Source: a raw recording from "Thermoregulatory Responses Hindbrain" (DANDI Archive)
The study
The authors image larval zebrafish hindbrain by two-photon microscopy, plane after plane, while a heating laser drives a slow, randomly fluctuating temperature and the tail is tracked. They ask how hindbrain activity relates to temperature and thermoregulatory behaviour.

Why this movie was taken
It is one of many recordings, not chosen for what it shows, and may be uneventful. Fish37, 5 days post fertilisation, mitfa -/- (pigment-deficient), dorsal hindbrain, plane 15 of 30. Single grey panel: pan-neuronal nuclear GCaMP6s (elavl3-H2B:GCaMP6s); round spots are neuronal nuclei, brighter as calcium rises. The vglut2a-mCherry channel is not shown. 197 frames, 0 to 493.3 s; each averages 6 raw frames (about 2.5 s), blurring fast events. Pixels 1 µm. Fixed contrast, gamma 0.8, slight smoothing; no motion or bleaching correction added; orientation may be rotated or mirrored. Warming runs throughout: 22.0 °C at 0 s, peaks near 28.3 °C at 130 s, about 24.3 °C at 210 s, 27.3 °C at 290 s, 24.5 °C at 450 s, 27.5 °C at 490 s. Tail movements (outside the image; small ones may be missed): 14, 86, 112, 129, 254-256, 289-291, 350, 425, 490 s.

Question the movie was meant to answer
Does the activity of neurons in this plane vary with temperature or with tail movements, and if so, where and when?

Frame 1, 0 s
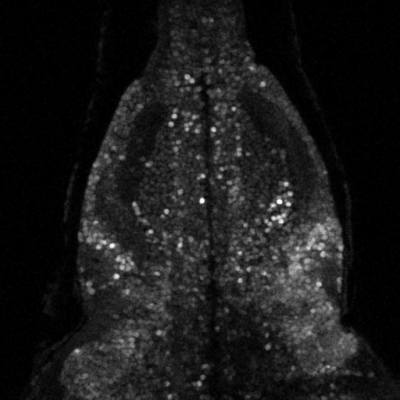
Neurons of the dorsal hindbrain are packed on both sides of a cell-free midline, and dark areas with few nuclei, probably neuropil where their axons and dendrites meet, lie laterally. The narrow end probably leads to the spinal cord, and the broad end, with its dense, finely grained lateral cell fields, probably lies toward the cerebellum. From other work, hindbrain circuits combine sensory input with internal state and drive spinal swimming circuits through reticulospinal neurons; heat reaches them largely from trigeminal and other sensory neurons. The experiment asks which cells follow temperature, its rate of change, or the swims themselves. Because H2B-GCaMP6s reports nuclear calcium, which rises and decays over seconds, it will show sustained firing better than single bursts.

At 22.0 °C, before the first listed tail movement, most nuclei are dim and a minority are bright: a compact lateral cluster on one side, a single cell beside the midline, and scattered lateral groups on the other side. The cluster has only a sparse, dimmer counterpart across the midline, which could mean one-sided activity or a tilted plane cutting different cells. One frame cannot separate tonic firing from high indicator expression; later changes in brightness can. Warming can also dim the indicator itself, so a uniform shift would be weak evidence for firing.

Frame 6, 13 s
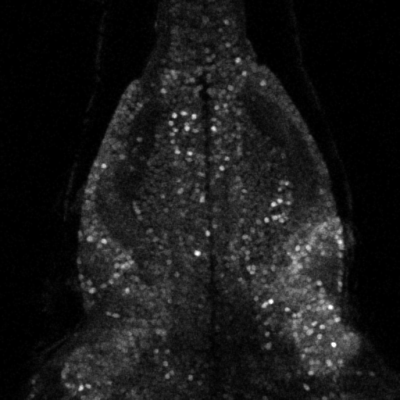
Different neurons have probably come into the optical section, so most of this change should not be read as a thermal response. Between about 3 and 8 s, discrete bright nuclei replace the fine-grained texture of the lateral cell field at the presumed cerebellar end, mostly on one side. Over the same seconds, the cells bordering the lateral neuropil also regroup on both sides and the neuropil pockets become clearer. Calcium can brighten a nucleus but cannot redraw neuropil borders; a small axial shift can, perhaps because heated tissue or mounting gel expands. Real activation of some cells in that field remains possible, but it would precede the 14 s tail movement by about 6 s.

The lateral cluster thins and dims gradually. By 13 s the bright midline-adjacent cell fades while another, nearer the broad end, appears; this frame's averaging may include the 14 s movement, so a motor response and displacement cannot be separated. Cells that recur in a stable plane will be the better test.

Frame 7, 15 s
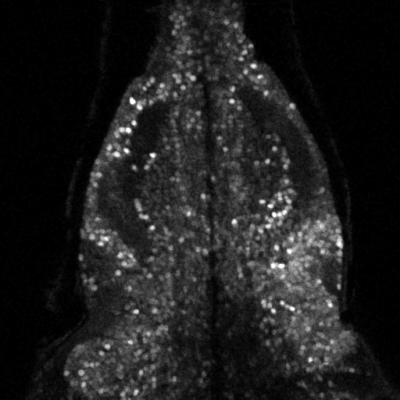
The tail movement at 14 s probably shifted the brain along the optical axis, so a different layer of hindbrain neurons now lies in the section. The group of bright nuclei beside the midline near the narrow end is gone within one frame, as is the brightest midline-adjacent cell. Nuclear GCaMP6s usually loses its signal over several seconds, too slowly for silencing alone to explain this. The neuropil pocket on one side is also darker and more sharply bounded, which calcium cannot do.

Some neurons may still be responding to the swim. Nuclei brighten along the lateral rim near the narrow end, mostly on one side, and in the arc bordering the opposite neuropil, where bright cells were already present at 13 s. Swim commands or sensory feedback from the tail could drive such cells, but newly exposed, already bright cells would look the same. Decay over the next few seconds in an unchanged layer would favour a motor-related response; steady brightness would favour displacement.

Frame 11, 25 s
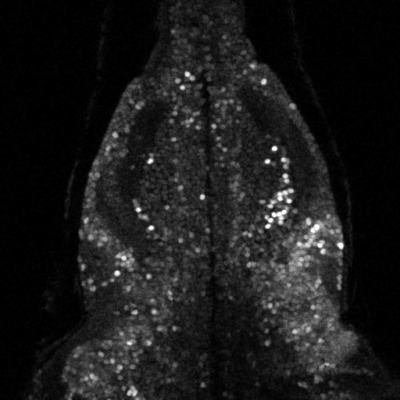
Two groups of hindbrain neurons part ways after the swim. Nuclei along the lateral rim near the narrow end lose calcium signal stepwise over about 10 s, as expected of nuclear GCaMP6s after a brief burst. This fits a swim-related response, but the adjacent neuropil pocket also narrows and loses contrast, so slow axial drift probably contributes.

The arc bordering the opposite neuropil instead brightens by 18 s and stays bright through 25 s. Many of its nuclei can be followed in place, so calcium probably rose within these cells and sustained firing is likely. A sparser row across the midline also brightens by 18 s, then partly fades. Farther along both borders toward the narrow end, a small pair and a near mirror-image group light up together by 18 s, so the border response is bilateral although the arc itself is one-sided. One midline-adjacent cell brightens more gradually.

The persistent activity could be an after-effect of the swim, a warmth response or spontaneous firing. A single swim during ongoing heating cannot separate these; later swims and cooling can. General dimming elsewhere is weak evidence of silencing.

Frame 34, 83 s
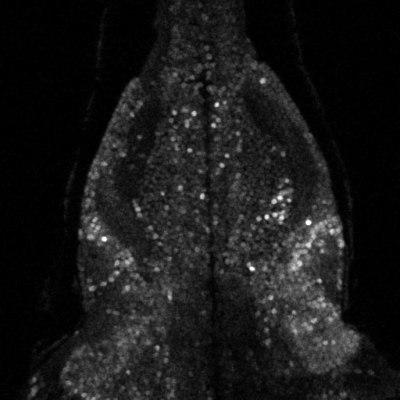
The arc of neurons bordering the neuropil keeps a shrinking core active, while its outlying cells lose calcium first. The sparse row toward the narrow end and two isolated cells dim strongly by 35 s, as does the row across the midline. The core fades more slowly, mostly by 55 s, and about a dozen nuclei remain bright in place through 83 s. This looks like activity outlasting the 14 s swim and partly subsiding, with no tail movement listed in between. If temperature was mostly climbing toward its 130 s peak, the arc is not simply tracking warmth, although heat-dimmed indicator and focal drift could contribute.

The lateral field still samples different layers: one bright cell at its edge is prominent at 45-55 s, weak at 63 s and back by 83 s, along with the surrounding texture, so its comings and goings are poor evidence of firing.

At 83 s a pair of nuclei near the broad end brightens where a dim one lay before. This precedes the 86 s movement, but nearby tissue borders also change, so displacement remains possible.

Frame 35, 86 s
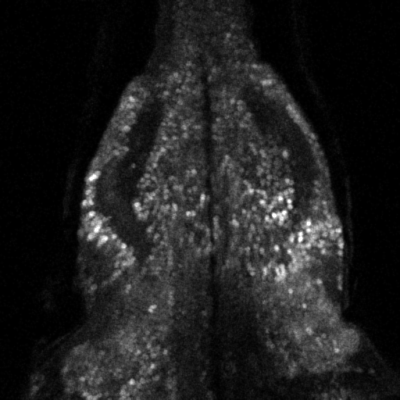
The 86 s swim again moves the hindbrain, and neurons from another depth probably replace many of those followed so far. The scattered bright cells on both sides of the midline near the narrow end disappear between consecutive frames, faster than nuclear GCaMP6s usually decays. One neuropil pocket widens and darkens, and elongated cell-poor strips, possibly axon tracts, appear beside the midline. Many nuclei look stretched along the body axis because the averaged frame includes the movement.

Within this new layer, neurons bordering the neuropil are bright on both sides, as are the lateral rim and the lateral groups toward the broad end. The arc's location stays bright, but its nuclei no longer match one for one, so its persistence cannot be assigned to the same cells. A swim-related rise is plausible, since the rim and arc also brightened around the 14 s swim, but displacement would repeat the same pattern. The pair near the broad end is no longer distinct, so its brightening at 83 s is weak evidence of pre-swim firing.

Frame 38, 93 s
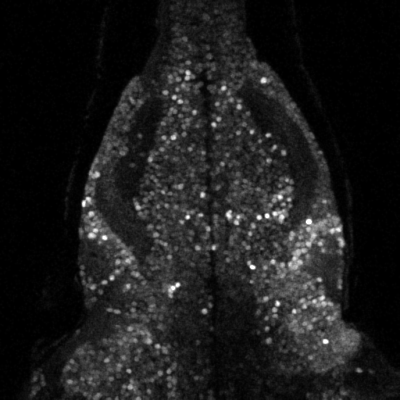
Many hindbrain neurons probably fired around the 86 s swim, and their nuclear calcium is now falling. By 88 s, round, bright nuclei line the inner borders of both neuropil pockets and extend toward the narrow end, on both sides of the midline. Most fade by 93 s. Between 91 and 93 s many can be followed in place as they dim, so decay after a brief burst is more convincing here than after the 14 s swim. Motor commands, sensory feedback or an arousing heat input could each drive such a bilateral response.

Displacement still contributes: rounded nuclei replace the elongated strips beside the midline, and the lateral field toward the broad end regains its cells, so the tissue is probably settling back toward its earlier depth. This makes the rise from 86 to 88 s hard to measure.

Cells in the arc's lower corner and a small group beside the midline stay bright while their neighbours dim, which suggests longer-lasting activity and argues against uniform thermal dimming.

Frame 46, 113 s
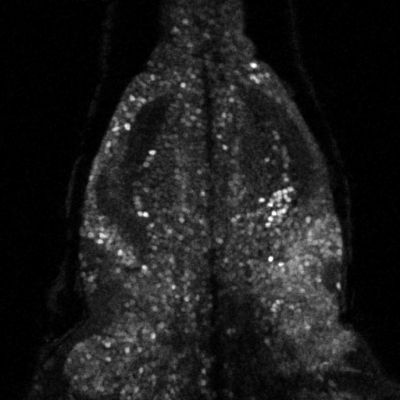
The hindbrain's post-swim activity keeps subsiding until 111 s. Nuclei between the neuropil pockets and toward the narrow end dim gradually on both sides, though temperature is probably still climbing. This fits decay of calcium after the 86 s swim better than warmth-driven firing, although heat-dimmed indicator may add to it. The arc's lower cluster stays bright in place, so these cells probably fire tonically; warmth could sustain them, but so could intrinsic activity.

Near the broad end, a midline-side cell group vanishes by 106 s and returns by 111 s with its surrounding texture, which indicates focal drift. A brighter cell across the midline fades and stays dim when that layer returns, so its calcium probably fell.

The 112 s swim displaces the tissue again: by 113 s the lateral field and neuropil borders have changed. Rim neurons near the narrow end are bright on both sides, as after earlier swims, but recurring exposure of the same layer could explain this. The cluster's bright nuclei look more numerous, perhaps for the same reason.

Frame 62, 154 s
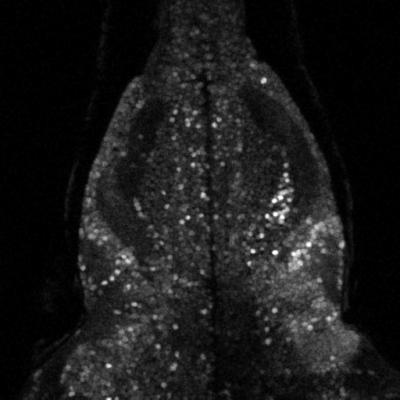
The 112 s swim and another at 129 s each recruit the same border neurons on both sides of the hindbrain. After the first, the row opposite the arc, the pair farther along that border and a near mirror-image group across the midline are bright by 116-118 s and dim by 126-128 s. After the second they brighten again by 131-136 s and mostly fade by 141-146 s. Rim nuclei brighten first, in the frame just after each movement, and start to fade sooner. Temperature rises from about 27 to 28.3 °C and falls to about 26 °C by 154 s without this double rise, so the response follows the swims, although the second swim coincides with the thermal peak and focal shifts accompany both.

The arc's core never goes quiet, but it brightens by about 40% after the 112 s swim, stays high through the second and eases only slightly by 154 s. Its row toward the narrow end also extends after each swim. The core therefore probably combines tonic firing with slow, swim-linked excitation. A small midline-side group toward the broad end, bright at 121-126 s and dim by 141 s, follows its own course, perhaps spontaneous or a response to late warming.

Nuclei bordering the lateral neuropil toward the broad end brighten from 133 s and remain bright at 154 s, when the tissue is already cooling. Sustained firing is possible, but the changing tissue border leaves displacement open.

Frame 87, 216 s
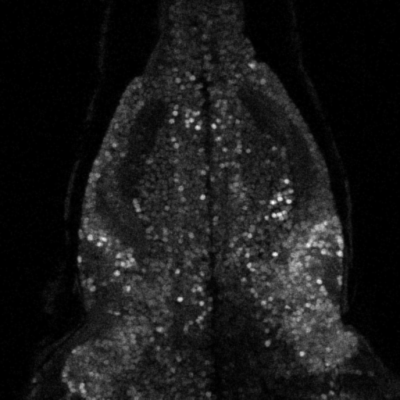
With no tail movements listed and the tissue cooling to about 24.3 °C, the arc's cluster slowly loses calcium. Its outlying cells toward the narrow end go first, by 174 s, and a core of roughly a dozen nuclei persists, dimmer by about a quarter, to 216 s. A single cell nearby and, until about 206 s, one beside the midline stay bright in place, so focus loss alone is unlikely, and cooling should if anything brighten the indicator. The cluster also shrank during the swim-free warming before 83 s, so slow decline of persistent, perhaps swim-boosted firing fits better than a response to temperature.

Neurons along the lateral neuropil toward the broad end lose their distinct bright nuclei by 164-171 s and stay dimmer at 196 s, when much of the 154 s layer seems to return, so their calcium probably fell.

The paired groups beside the midline near the narrow end stay active throughout, probably tonically. A curved row beside the midline toward the broad end lights up at 211 s and stays bright at 216 s. It is absent at 209 s in tissue that closely matches the 216 s layer, so these cells probably became active, near the coolest moment of the interval and without a listed swim. They could be responding to cooling or firing spontaneously.

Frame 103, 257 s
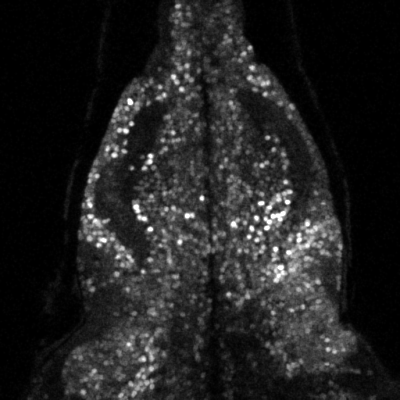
The 254-256 s swim coincides with the broadest rise in hindbrain nuclear calcium so far, after at least 33 s of near-quiet. By 257 s neurons are bright along the rim, toward the narrow end, along both inner neuropil borders and in the lateral bands, on both sides. Displacement contributes: the paired groups beside the midline near the narrow end, bright at 249 s, are gone, too fast for usual nuclear GCaMP6s decay. But a midline cell holds its position, and a short row on the neuropil border opposite the arc, dim through 249 s, brightens in place, so real firing is likely. The curved row toward the broad end dims in steps instead, so it may be falling silent as much as leaving focus. Motor commands, tail feedback or arousal could drive the rise.

Warming from 24.3 to about 26 °C between 210 and 250 s brought no comparable rise, which argues against simple temperature tracking, though a thermal threshold could trigger both swim and firing. The arc's core stopped declining and held steady until the swim, then the bright cluster expanded toward the broad end, consistent with a swim boost to tonic cells.

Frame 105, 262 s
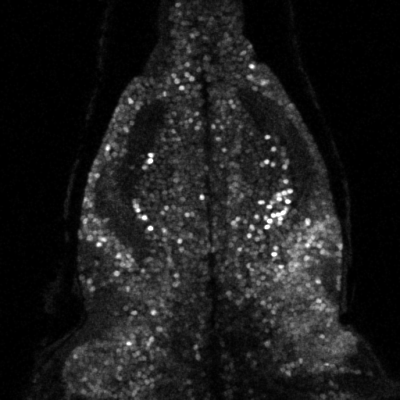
After the swim, hindbrain neurons separate into a group whose calcium falls within seconds and a group that stays bright longer. The lateral rim dims on both sides, and two neighbouring cells near the midline, level with the arc, fade stepwise in place through 259 and 262 s. This fits the decay of nuclear GCaMP6s after a brief burst. Temperature is almost flat near 26.2 °C, so neither the burst nor its loss follows the heat.

The short row on the neuropil border opposite the arc, a pair farther along that border toward the narrow end, a near mirror-image group on the arc's side, the midline cell and the arc's core barely dim. Five seconds is too short to tell whether the swim-evoked groups are still firing or only clearing calcium more slowly; the core, already active before the swim, is probably firing. The arc's extension toward the broad end fades first, so the swim's boost may be shorter-lived there.

Displacement still contributes: by 262 s round nuclei sharpen beside the midline near the narrow end, and a neuropil pocket loses contrast, so the tissue is probably settling back. Losses in the lateral field at the broad end therefore remain ambiguous.

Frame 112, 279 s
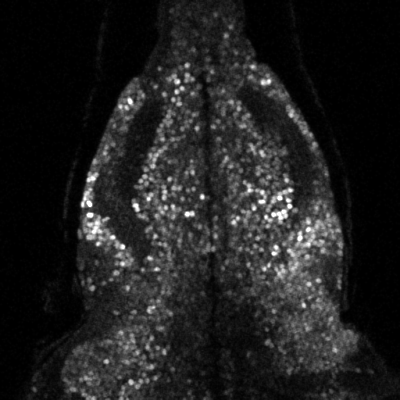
A second hindbrain-wide calcium rise probably follows a brief body movement missing from the tail list: at 277 s nuclei smear along the body axis, as during the 86 s swim, and by 279 s neurons brighten on both sides along the rim, inner neuropil borders, medial fields and lateral bands. The midline cell keeps its position, and two neighbouring cells near it, which faded after the 254-256 s swim, appear bright again, so movement-linked firing seems to recur in the same cells. The set of neurons that rises resembles the 86 s response more than the 254-256 s one: the medial fields join strongly, and the group farther along the arc's border rises little. A different kind of movement could explain this, but the tissue also sits at a depth like that after the 86 s swim, with sharper neuropil pockets and changed narrow-end groups.

Before this, the row opposite the arc and the pair farther along that border dimmed stepwise in place, becoming faint by 272 s, as a decaying swim response would. The midline cell and narrow-end groups stayed bright and the arc shrank toward its core. Temperature was almost flat at 26.2-26.4 °C, so neither the fading nor the new rise follows warming.

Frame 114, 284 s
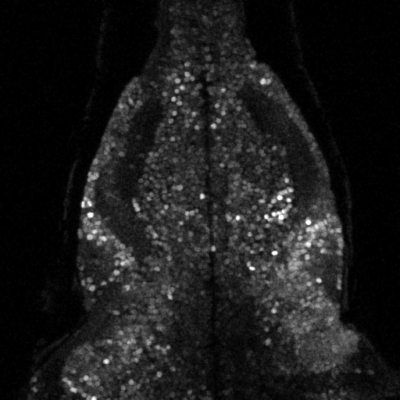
The hindbrain is shutting down most of its second activity burst, leaving the same persistent cells active. Between 279 and 284 s nuclear calcium falls stepwise on both sides, along the inner neuropil borders, the rim and the medial fields. The two neighbouring cells near the midline fade as they did after the 254-256 s swim. This repeat supports a brief, swim-linked response at about 277 s, and because temperature was probably still rising, the cells are not simply following warmth.

The midline cell and the arc's core stay bright in place, while the arc's extension toward the midline and broad end dims first. The row opposite the arc also dims, sooner than after the previous swim, though it may be partly leaving focus.

The tissue is probably settling back again: the neuropil pockets lose contrast and narrow-end groups reappear beside the midline. A cell between midline and arc, and a pair nearer the broad end, become prominent by 284 s, so late activation or refocusing could explain them.

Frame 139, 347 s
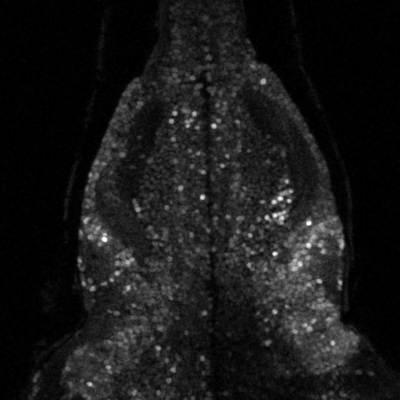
The 289-291 s swim probably recruits paired groups of hindbrain neurons along both inner neuropil borders. By 294 s the row opposite the arc and the pair farther along that border are bright again, as after the 254-256 s swim, together with a roughly mirror-image group across the midline. The arc also strengthens and extends a row toward the narrow end. Medial fields stay dim, so refocusing alone is a poor explanation, although narrow-end groups suggest some displacement.

These responses decay at different rates: the paired groups are largely gone by 305 s, while the arc's extension shortens stepwise to near its core by 327 s. The cell between midline and arc fades by 317 s, so its prominence at 284 s may have been real activity. The swim coincided with a temperature peak of 27.3 °C, so heat could have helped trigger it. Temperature then fell to 25.7 °C by 310 s and climbed back to about 26.5 °C by 347 s. The extension kept fading through both phases and the core, midline cell and narrow-end groups stayed active, which favours a decaying swim response over tonic firing rather than temperature tracking.

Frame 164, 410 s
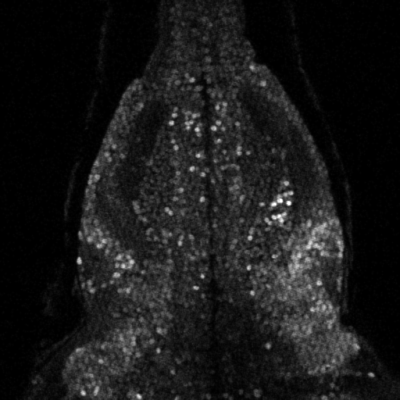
The hindbrain responds to the 350 s swim and then to a second, unlisted movement at about 370 s, with different border cells each time. By 352-355 s the rim, the arc, the row opposite it and the group farther along the arc's own border brighten, and the arc gains a row toward the narrow end. The rim fades within about 5 s, the border groups largely by 367 s. The tissue cools only from 26.6 to 26.1 °C meanwhile, so these cells follow the swim better than heat.

At 370 s nuclei smear along the body axis, and by 372 s the arc's core regains its post-swim level while rim and lateral cells brighten, most clearly opposite the arc. One cell of the pair on the border opposite the arc lights up strongly and is still bright at 380 s. The row beside it rises only slightly, and the mirror group and the arc's extension hardly at all. Temperature is flat near 26.1 °C, so warming did not drive this burst. A movement that recruits other cells or a different imaging depth could explain the selectivity.

The arc's core settles by 383 s and then stays active in place to 410 s with little further loss, although the tissue cools to about 25 °C; the narrow-end groups also persist, consistent with tonic firing. A one-sided group toward the broad end is bright at 367 s and gone by 378 s, which the 370 s displacement could explain. At 410 s changed tissue texture suggests focal drift, so the dimmer midline cell is weak evidence of silencing.

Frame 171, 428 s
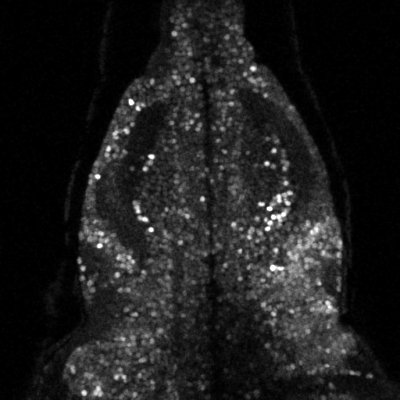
The 425 s swim reactivates hindbrain neurons that responded to earlier swims, this time in cool tissue that has held near 24.8 °C for about 15 s. The arc's core is steady through 423 s, then brightens by 428 s and gains a row toward the narrow end. The row opposite the arc, faint but visible beforehand, brightens in place, as does the pair farther along that border, and a near mirror-image group lights up on the arc's side. The lateral rim, more strongly opposite the arc, and many cells at the narrow end also become bright. That this bilateral pattern recurs with no warming is good evidence that swims or arousal, rather than heat itself, drive these cells.

Their calcium rises mainly after the motion-smeared 425 s frame, consistent with slow nuclear signals, so the firing could accompany or follow the swim. One lateral cell toward the broad end is already bright at 425 s. Displacement still contributes, since narrow-end midline groups dim. The midline cell is clear again, so its 410 s dimming was probably drift.

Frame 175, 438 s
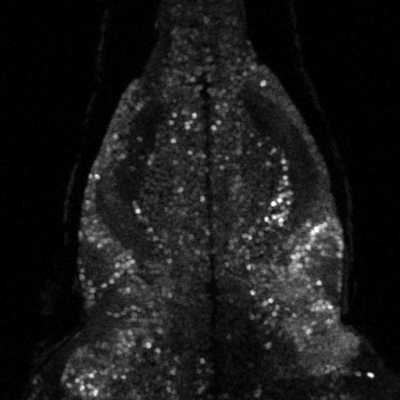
Hindbrain neurons are winding down from the 425 s swim, and the decay is convincing here because the tissue alternates between two slightly different depths that can each be compared with themselves. At the depth shared by 428, 433 and 435 s, rim and narrow-end nuclei lose much of their calcium signal by 433-435 s, whereas the row opposite the arc and the pair farther along that border stay bright to 433 s, then start to dim. At the depth seen at 430 s and again at 438 s, the same row and pair are clearly fainter the second time, as are two isolated cells medial to the arc. Longer firing or slower calcium clearance could explain the difference between groups.

The tissue warms by only about 0.4 °C from 430 to 438 s, too little for heat-dimming of the indicator to explain losses this large and this selective. The arc's core and its row toward the narrow end persist, while the midline cell loses roughly a quarter of its signal at either depth. The narrow-end midline groups regain contrast, perhaps through refocusing as much as firing.

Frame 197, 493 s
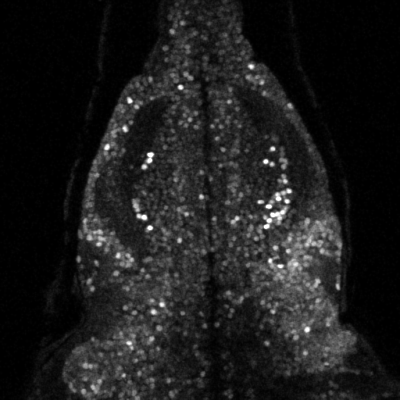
The arc and its partners across the midline respond again to a swim, after failing to follow the warming before it. As temperature climbs from 24.5 °C at 450 s to 25.7 °C by 470-480 s, the arc loses its row toward the narrow end and its medial outliers by 466 s, then holds a dimmer core through 483 s. Heat-dimmed indicator may contribute, but the midline cell stays visible in place and regains some of its signal by 478 s.

The 490 s swim comes during a steep rise to 27.5 °C. Within about 3 s the arc core and its outliers brighten. So do the row opposite, the group farther along that border, a near mirror-image group across the midline, and rim cells. This resembles the 289-291 s response near a similar peak, and the same bilateral pattern appeared at the cooler 425 s swim. Motor, sensory-feedback or arousal signals therefore explain these cells better than temperature itself, though heat may promote the swims.

Narrow-end midline groups fade, as does a midline-side cluster toward the broad end that had emerged by 476 s, probably through displacement. The recording ends before decay can be tested.

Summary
Hindbrain circuits combine sensory input with internal state and drive spinal swimming circuits, and nuclear GCaMP6s reports their firing slowly. Throughout, a one-sided arc of neurons beside the neuropil kept an active core, already bright at 0 s, before any listed swim. It shrank during quiet periods, in both warming (25-83 s) and cooling (154-216 s), and brightened after every listed swim. Around each swim, 16-42% of about 700 nuclei rose by more than half within about 6 s, against 1-7% in quiet periods: the lateral rim, the inner neuropil borders on both sides and sometimes the medial fields. Depth shifts inflate these fractions, so only cells followed in place are good evidence of firing. Similar bursts at 279 and 372 s followed motion-smeared frames (277 and 370 s) that are not in the tail list, so small movements were probably missed. Rim and medial cells peaked first and lost half their rise in roughly 3-8 s; border groups and the arc's extension often peaked a few seconds later and halved in about 5-13 s.

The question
The movie answers partly. Activity varies with tail movements, mainly in the arc, the row opposite it, the groups farther along both neuropil borders and the rim. The best evidence is the in-place rise at 18, 118, 257, 294, 355, 428 and 493 s and its decay afterwards. Frame averaging cannot show whether firing preceded or followed movement, so command, feedback and arousal remain possible.

No group clearly tracked temperature. In quiet periods under 1% of nuclei followed it closely, no more than chance, although a steady modulation of about 20% would have shown in over half of them. About 2% followed its rate of change, barely above chance. The arc declined in both warming and cooling, and the 425 s response came at a flat 24.8 °C. The nine listed swims did tend to come during warming, on average 0.6 °C over the preceding 10 s, so heat may act through swimming. Weak or threshold responses remain possible, because swims, focal shifts and heat-dependent indicator brightness interfere.

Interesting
1. The arc's tonic core stayed on one side for 493 s, with a sparser, mainly swim-evoked row opposite. This could be lateralised persistent activity. In other work, the hindbrain turning region in rhombomeres 2-3 alternates sides [PMC4841782], faster in warmer water [PMC10171858], but no switch appeared here. Caudal eye-position circuits also hold persistent activity [PMC6936144], and eye position is not shown. A tilted plane or unequal expression could also explain it. Confidence is low to moderate. Adjacent planes, repeated fish, eye tracking and turn direction would test it.

2. Neighbouring groups decayed at different rates after the same swim, notably at 257-272 and 294-327 s. Recurrent circuits may hold a trace of recent movement or arousal, or calcium clearance may differ. Confidence in the difference is moderate, in its cause low. Voltage imaging or brief optogenetic activation could separate these.

3. Two recruitment patterns appeared. At 86 and 277 s the medial fields lit up broadly, and the same nuclei tended to rise both times. At 14, 289, 425 and 490 s the near mirror-image border groups dominated, at 23.5 to 27.4 °C, so warmth does not seem to gate them. Different movements, such as struggles and swims, could call on different populations, but the 86 and 277 s tissue also shared a displaced depth. Confidence is low. Tail kinematics with depth-corrected volume imaging would test this.

